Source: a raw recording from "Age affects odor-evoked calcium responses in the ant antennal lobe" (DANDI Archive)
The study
The authors image odour-evoked calcium signals in the antennal lobe of living clonal raider ants (Ooceraea biroi, clonal line B) and ask whether odour coding differs between young, nurse-like ants (about two weeks old) and older, forager-like ants (about two months old). Ants received five general odorants, two alarm pheromones or paraffin oil solvent; odours were at 3% or 48%.

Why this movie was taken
It is one trial of many, not chosen for what it shows. A 15-day-old worker receives 3% 4-methyl-3-heptanol, an alarm pheromone, triggered from 2.4 to 7.4 s. GCaMP6s in Orco-positive olfactory sensory neurons reports calcium in their axons in the glomeruli. Two-photon imaging of the right antennal lobe; up is lateral, right anterior, though the picture may be rotated or mirrored. Top row: mean of 4 planes 25-70 µm deep; bottom: mean of 4 planes 85-130 µm deep. Left: fluorescence, contrast set separately for each row. Right: dF/F against the first 3 volumes (dark grey none, brighter a rise, black -25% or lower). 40 volumes, 1.21 s apart, 0 to 47.18 s; 0.385 µm per pixel. Only 8 of 33 planes are used, so glomeruli elsewhere are missed. Planes are aligned in x and y only: depth shifts can cause flicker or lobe-wide mottling, and bleaching slow dimming.

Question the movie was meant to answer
Does calcium in the glomeruli of this young ant change around the pheromone stimulus, and if so where, when and in which direction?

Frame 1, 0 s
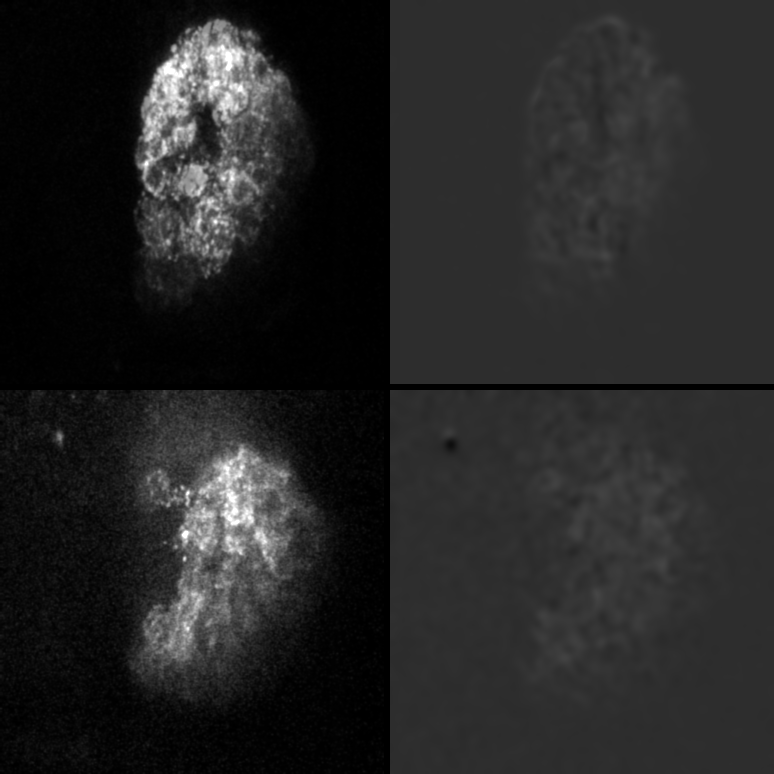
The olfactory sensory neurons of this young worker are at rest. Their Orco-positive axons run from the antenna into the antennal lobe, where, as known from other insects, neurons sharing an odorant receptor generally converge on the same glomerulus and pass their signal to projection neurons and local interneurons. Odour opens Orco-containing receptor channels, the neurons fire, and calcium enters their terminals; GCaMP6s therefore reports this sensory input, not the lobe's output.

In the shallow planes the axon terminals form tightly packed glomeruli, some round and filled, others brighter at the rim, around a dark core that probably holds unlabelled neurites. In the deeper planes the labelled axons look more streaked, probably bundles running between glomeruli, and a small ring-like glomerulus sits apart from the main mass. Brightness here reflects sensor amount and axon density as well as resting calcium, so a bright glomerulus is not necessarily an active one.

The dF/F maps show only faint mottling and no discrete glomerular rise, though this volume belongs to its own baseline and should look nearly flat. The alarm pheromone comes at 2.4 s; the test is whether a few glomeruli, many, or none in these planes respond, and whether calcium rises or falls.

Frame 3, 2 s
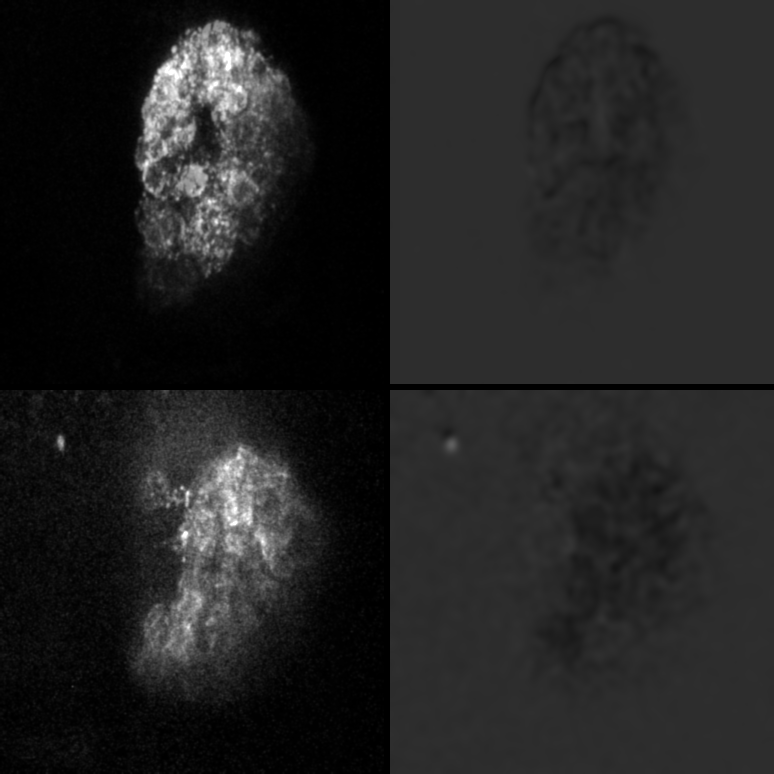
The sensory axons show no odour response yet: no single glomerulus has gained or lost calcium apart from its neighbours. This volume falls at about 2.4 s, just as the odour is triggered, and the pheromone must still travel to the antenna, open receptor channels and drive spikes into the lobe before GCaMP6s can brighten.

What changes is a slight, lobe-wide dimming, stronger in the deeper planes and following no glomerular borders. Inhibition of the terminals by local interneurons could in principle lower calcium broadly, but it would need a trigger, and there has been almost no time for one. A small depth shift of the brain, perhaps with some bleaching, is more likely, since an isolated spot outside the lobe brightens while the lobe dims. All three volumes so far form the baseline, so this drift gives a sense of the noise that a real glomerular response must exceed.

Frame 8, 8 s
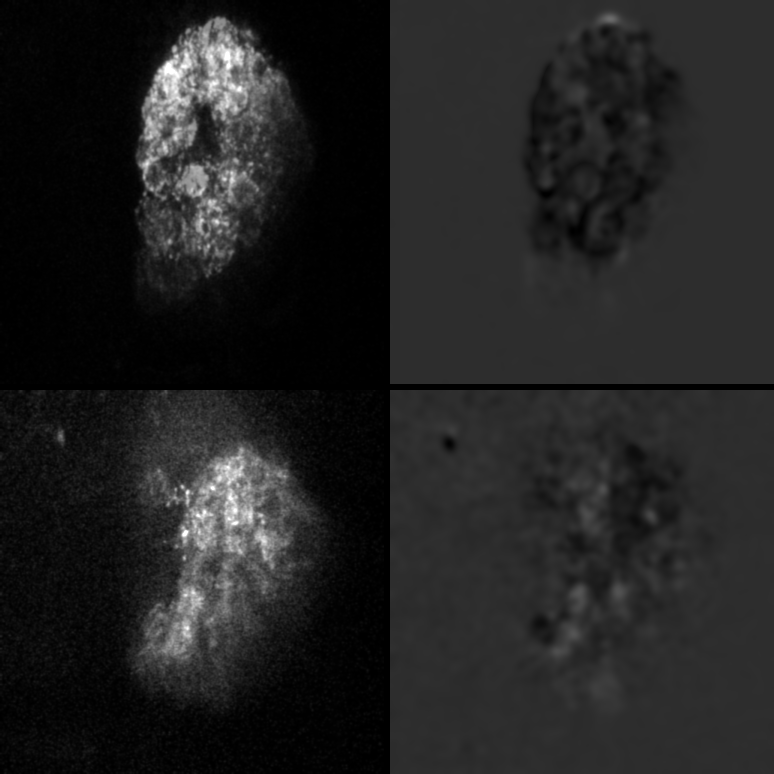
The sensory axons begin to respond only near the end of the odour pulse. Through 6 s both depths merely darken patchily, by about 10%, in patches that shift between volumes. From about 7 s one compact patch at the medial margin of the deep lobe, about 12 µm across and so probably a glomerulus, brightens by roughly half and is still bright at 8 s; before that it varied by only about 10-15%. It looks faint in the change map because its resting signal is low, roughly an eighth of the lobe's.

This is probably calcium entering terminals driven by 4-methyl-3-heptanol: in a second trial with this odour the same ant brightens at the same place and nearly the same time, whereas with paraffin oil alone it does not. The 5 s delay is long for olfactory neurons and may lie mostly in odour delivery, but the movie does not report when the odour reached the antenna.

Weaker brightening along nearby deep axons from 7 s, and in the lateral half by 8 s, is less certain, since one medial patch had flickered on at 5 s and off at 6 s. A bright sliver along the lateral edge of the shallow lobe and a dark mark where the isolated spot outside the lobe sat point to tissue movement, which may contribute there.

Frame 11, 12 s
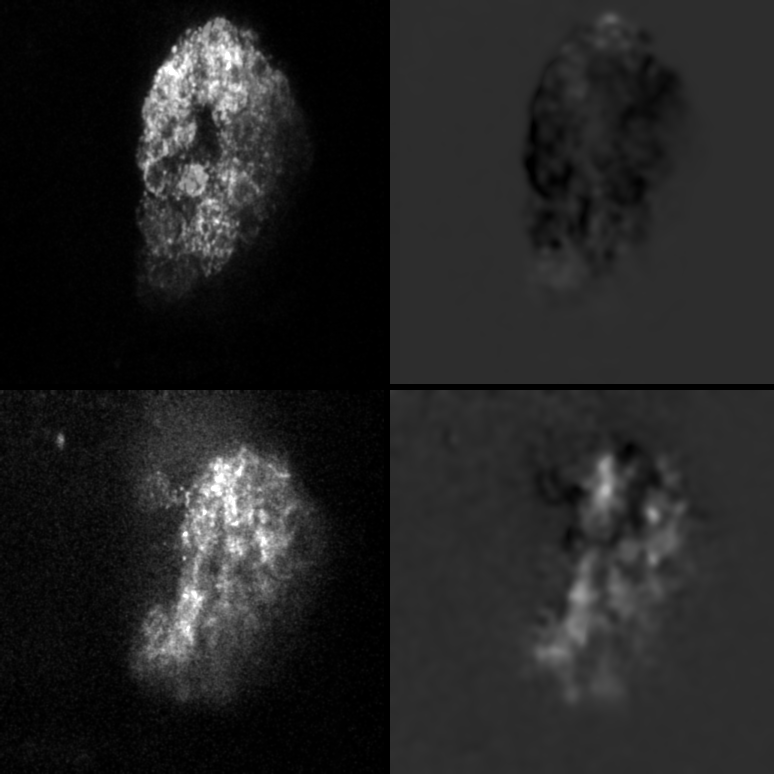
The sensory axons keep gaining signal after the pheromone has ended. By 12 s the medial glomerulus of the deep planes has roughly doubled its starting signal, and a dim glomerulus at the medial-posterior end of the shallow lobe has risen by about a quarter since 10 s, although most other shallow glomeruli darken. The same two places brighten in this ant's second trial with the odour but not with solvent alone, so lingering 4-methyl-3-heptanol is probably still driving some receptor neurons, with slow clearing of calcium and slow GCaMP6s decay prolonging the signal.

A longer deep band toward the medial end and a streak near the lateral end also strengthen, by about 50% and 40%, and patches along the anterior side join last. The band keeps its fine axon pattern as it brightens, as expected if the same axons gain calcium. Around the streak the pattern itself changes, and losses, including the small ring-like glomerulus, lie directly beside the gains. The deep rise is therefore probably a mixture of sensory input and a depth shift of the brain, and an odour-triggered movement is not excluded.

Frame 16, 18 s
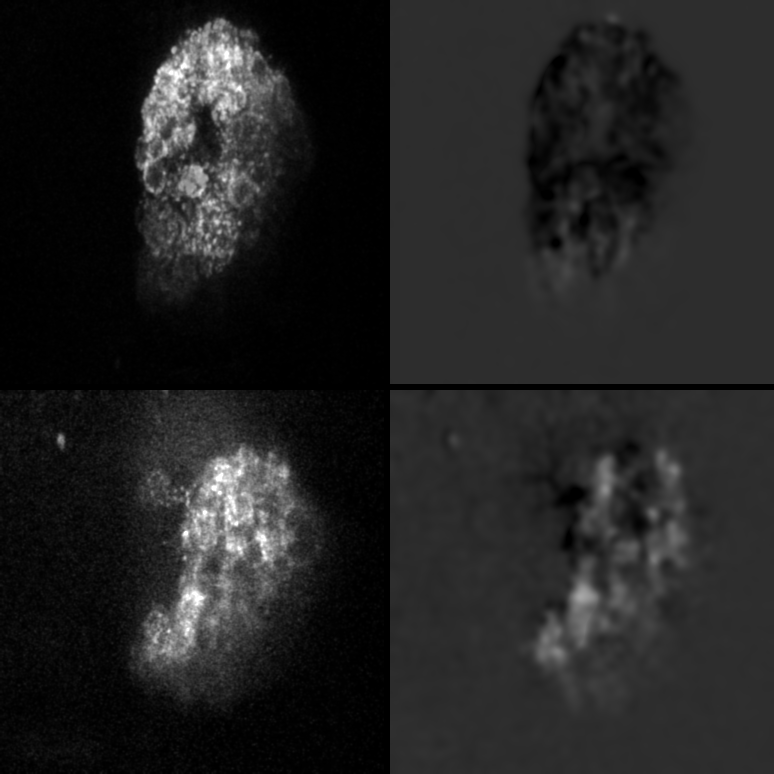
The probable pheromone response now separates into parts that decay at different rates. The medial glomerulus of the deep planes, about double its starting signal at 12 s, has lost more than half of that gain by 18 s, nearly 11 s after the odour ended. The shallow medial-posterior glomerulus peaks later, about 40% up near 15 s, and is still raised at 18 s. Receptor neurons could differ in how long they keep firing as the pheromone clears, but this movie does not measure spikes or odour concentration.

The longer deep band stays 50-60% above its start. The patch at its posterior side becomes rounder, the lateral streak weakens and the anterior-lateral edge gains, while losses deepen beside the small ring-like glomerulus. This redistribution suggests that moving tissue contributes to the broader pattern.

Most shallow glomeruli darken more deeply at about 15 s, in spots with paler surrounds, then partly recover laterally by 18 s while a dark belt remains across the middle. Bleaching alone would not reverse, and inhibition would not be expected to peak so late, so brain movement probably contributes most to that darkening.

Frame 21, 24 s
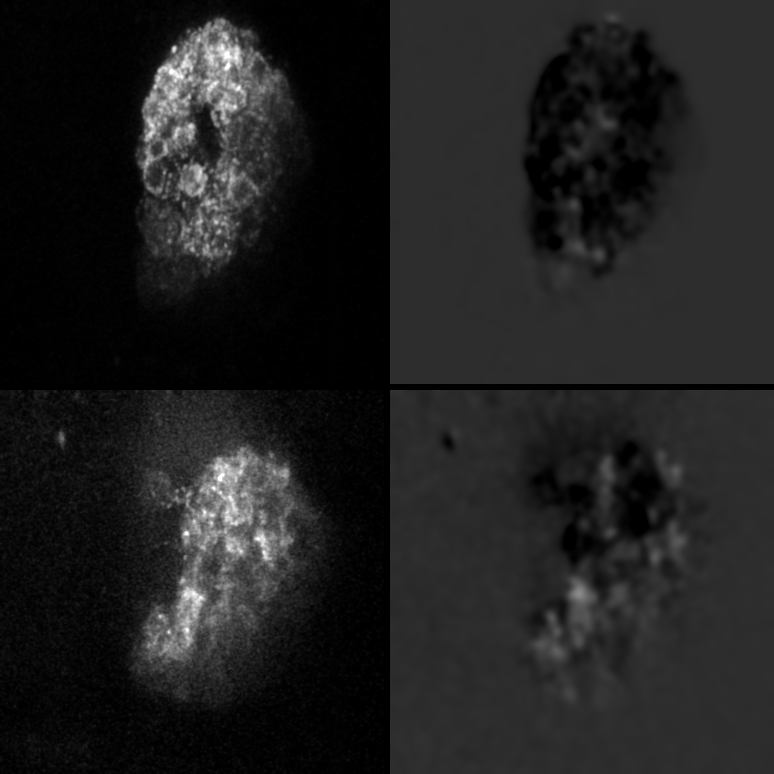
The sensory axons lose much of the raised signal, some 17 s after the odour ended. The shallow medial-posterior glomerulus returns to about its starting level by 23-24 s. The medial glomerulus of the deep planes fluctuates between about 20 and 50% above its start, and the longer deep band slips from about 60% at 19 s to 40% at 24 s. This uneven return fits receptor neurons falling silent as lingering pheromone clears, with calcium and GCaMP6s following slowly.

Movement is superimposed. The anterior-lateral edge, bright until 23 s, fades abruptly by 24 s while losses deepen through the lateral half and around the small ring-like glomerulus, and the isolated spot outside the lobe darkens too.

Most shallow glomeruli darken in spots at 19-21 s, recover partly at 22-23 s, then darken widely at 24 s, when several show darker centres inside brighter rims. Repeated odour-independent inhibition could lower calcium, but the changing glomerular profiles fit the brain shifting back and forth in depth better.

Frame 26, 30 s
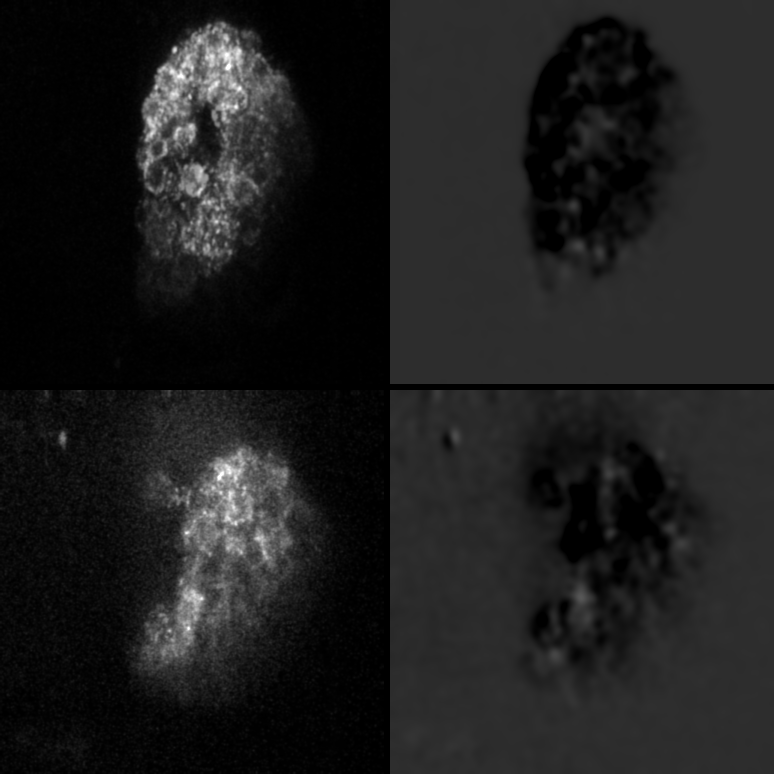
The probable pheromone response fades out between 24 and 30 s. The medial glomerulus of the deep planes is last clearly raised at 28 s; by 29 s it has dropped to about 15% below its start, the same as the deep lobe as a whole, so its extra signal has gone about 22 s after the odour ended. The longer medial band also fades, with slight recovery at 28 s, and is only some 15% up at 30 s.

The fall below baseline needs another explanation than clearing calcium, because it spreads through both depths. Part of the patch beside the medial band goes dark by 29-30 s, and losses in the lateral half merge around a streak that stays brighter. The isolated spot outside the lobe shows loss directly beside gain at 30 s, the signature of sideways displacement. The shallow glomeruli ease at about 28-29 s but are widely dark by 30 s, and the lateral tip that had brightened earlier is dark too. Bleaching and a depth shift probably add together; slow suppression of sensory input remains possible but is not tied to odour timing.

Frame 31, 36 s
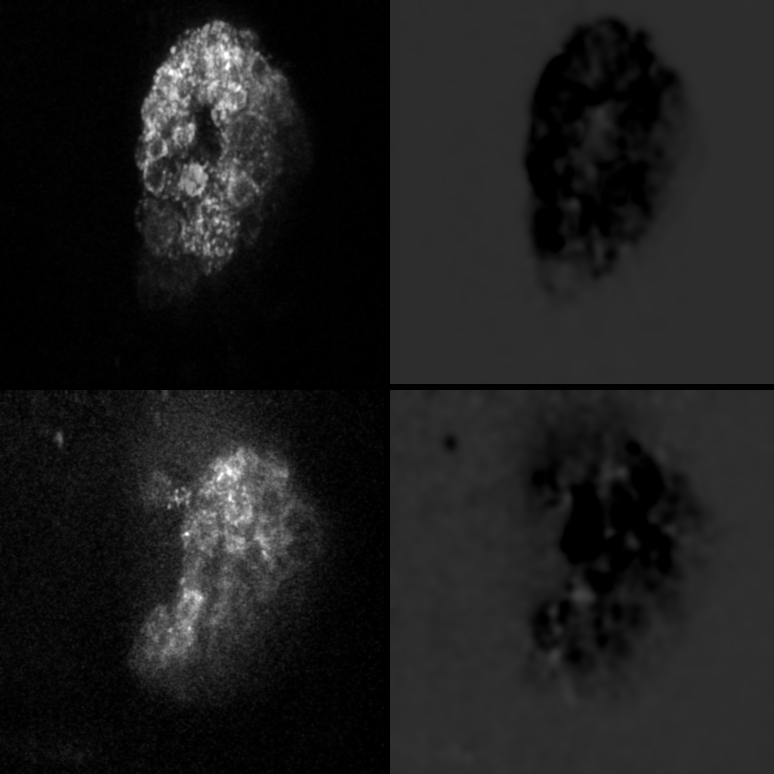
The sensory axons remain below their starting signal, with no new glomerular rise almost 29 s after the pheromone ended. The medial glomerulus of the deep planes stays as dim as the lobe around it, so its earlier signal has not returned. The last of the gain in the medial band shrinks to a small patch at its lateral end, while the lateral losses join and break up the streak that had stayed brighter between them. These losses ease at 34 s and deepen again at 35-36 s, too irregularly to read as a slow calcium change alone. Puncta beside the small ring-like glomerulus become sharper, as if other axons are moving into these planes.

The shallow glomeruli stay widely dark, easing only briefly at about 33 s. Diffuse signal lateral to the deep lobe has also dimmed by about a quarter, so the persistent loss is not specific to glomeruli and probably combines bleaching with a lasting depth offset. A slow fall in resting calcium cannot be excluded, but nothing ties it to the odour.

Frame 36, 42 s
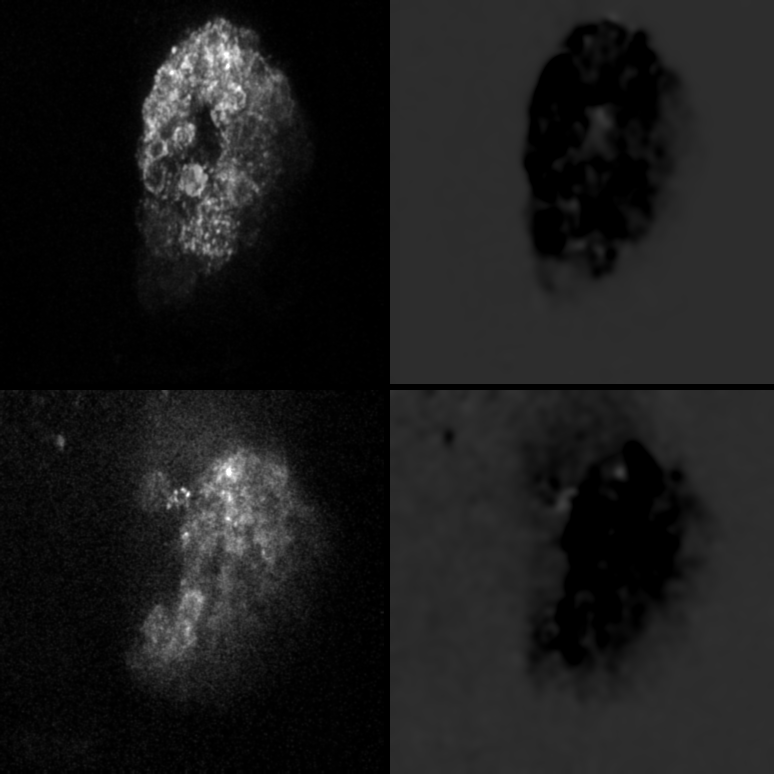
The sensory axons lose still more signal, and almost the whole deep lobe is now below its starting level, by about a third on average, some 35 s after the pheromone ended. The loss pauses at 39 s, then from 40 s joins the lateral half to the medial end and erases the last small gain in the medial band.

A real calcium decline should dim terminals without changing their shape. Instead, puncta beside the small ring-like glomerulus gather into a clear ring and return to about their starting signal, a spot near the lateral end stands out, and a shallow rimmed glomerulus on the anterior side blurs. Different axons are probably moving into these planes, on top of bleaching. One round, filled shallow glomerulus is briefly less dimmed than its neighbours at 40-41 s, too late and too short-lived to read as a response.

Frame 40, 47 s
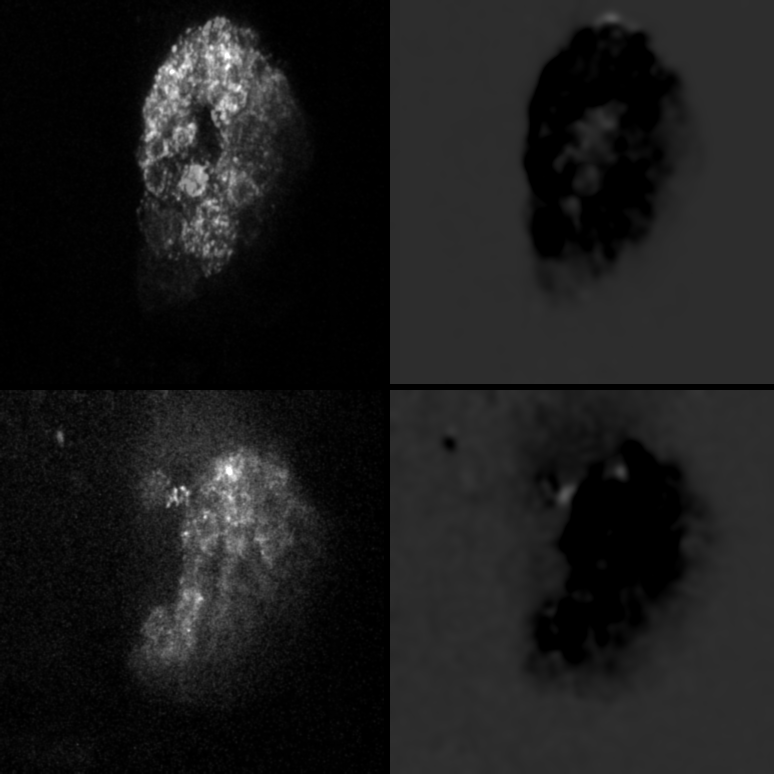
The sensory axons end the trial well below their starting signal at both depths, 40 s after the pheromone ended, with no late glomerular rise. The deep lobe hardly changes. Puncta beside the small ring-like glomerulus switch between a ring and a jagged cluster from volume to volume, as expected if tissue keeps shifting through the planes. At 47 s the round, filled shallow glomerulus is again less dimmed, along with tissue around the dark core; its small rimmed neighbours blur while the lateral margin gains a thin bright edge, so movement explains this better than renewed firing.

The odour-linked signal was therefore over long before this final loss. A compact deep glomerulus at the medial margin rose from about 7 s, roughly doubled and sank to the level of its surroundings by 29 s, and a shallow medial-posterior glomerulus followed more weakly. This ant's antennae probably detected the pheromone, as antennal recordings show for this species (PMC9941220). The final dimming, in glomeruli and diffuse signal alike, has no odour timing and probably adds bleaching to a depth offset.

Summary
Orco-positive olfactory sensory neurons carry odour signals from the antenna to glomeruli, where spikes let calcium into their axon terminals; GCaMP6s reports this input, not the lobe's output. At 0-2 s the axons of this young worker are at rest, with only faint drift. While 4-methyl-3-heptanol is on (2.4-7.4 s) both depths at first only darken patchily. From about 7 s one compact, dim patch at the medial margin of the deep lobe, about 12 µm across and probably a glomerulus, brightens. It roughly doubles by 12 s, loses more than half of that gain by 18 s, and is no brighter than its surroundings by 29 s. A dim medial-posterior glomerulus in the shallow planes rises from about 10 s, peaks 40% up near 15 s and is back by 23-24 s. A longer deep medial band, a lateral streak and the anterior side also brighten, in a pattern mixed with losses and changing axon texture. Most shallow glomeruli darken and partly recover several times. By 47 s both depths are dimmed by about a third. Glomerular profiles sharpen and blur, so the brain is probably moving in depth, with bleaching adding to the final loss.

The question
Yes, probably. Calcium rises in a few places, late. The clearest rise is in the deep medial glomerulus, starting about 5 s after the trigger, and a weaker one follows in the shallow medial-posterior glomerulus. A second trial with this odour in the same ant gives a rise at both places with similar onset, two other young ants given the odour brighten near the deep medial margin from about 7 s, and paraffin oil alone in this ant gives neither. Part of the broader deep brightening recurs in the second trial and is probably calcium too, but movement contaminates it. An odour-triggered movement of the brain could also recur, so calcium is the likeliest reading and not proven. No odour-locked fall is convincing: the dimming spreads through glomeruli and diffuse signal and deepens to the end. Glomeruli in the unused planes may also respond.

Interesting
1. Some shallow glomeruli look filled while others are brighter at the rim, clearly so at 24 s. Sensory axons may end mainly in the outer layer of some glomeruli, as traced axons do in honeybees (PMC4148592). Confidence is moderate, because changing depth can create rims. A still, high-resolution stack with a synaptic marker and labelled projection neurons would test it.

2. A small ring-like glomerulus and its puncta lie apart from the deep mass. They could be a separately supplied glomerulus and its incoming axons, or one edge of a larger group. The separation is clear in these planes, but its meaning is uncertain. Tracing axons through all 33 planes would settle it.

3. The medial glomerulus starts about 5 s after the trigger and stays raised for some 20 s after the odour ends. Slow delivery and lingering pheromone are the simplest explanations, but prolonged firing of its receptor neurons is possible. Measuring odour concentration at the antenna during imaging, with a calcium-insensitive fluorophore in the same axons to remove movement, would separate them.

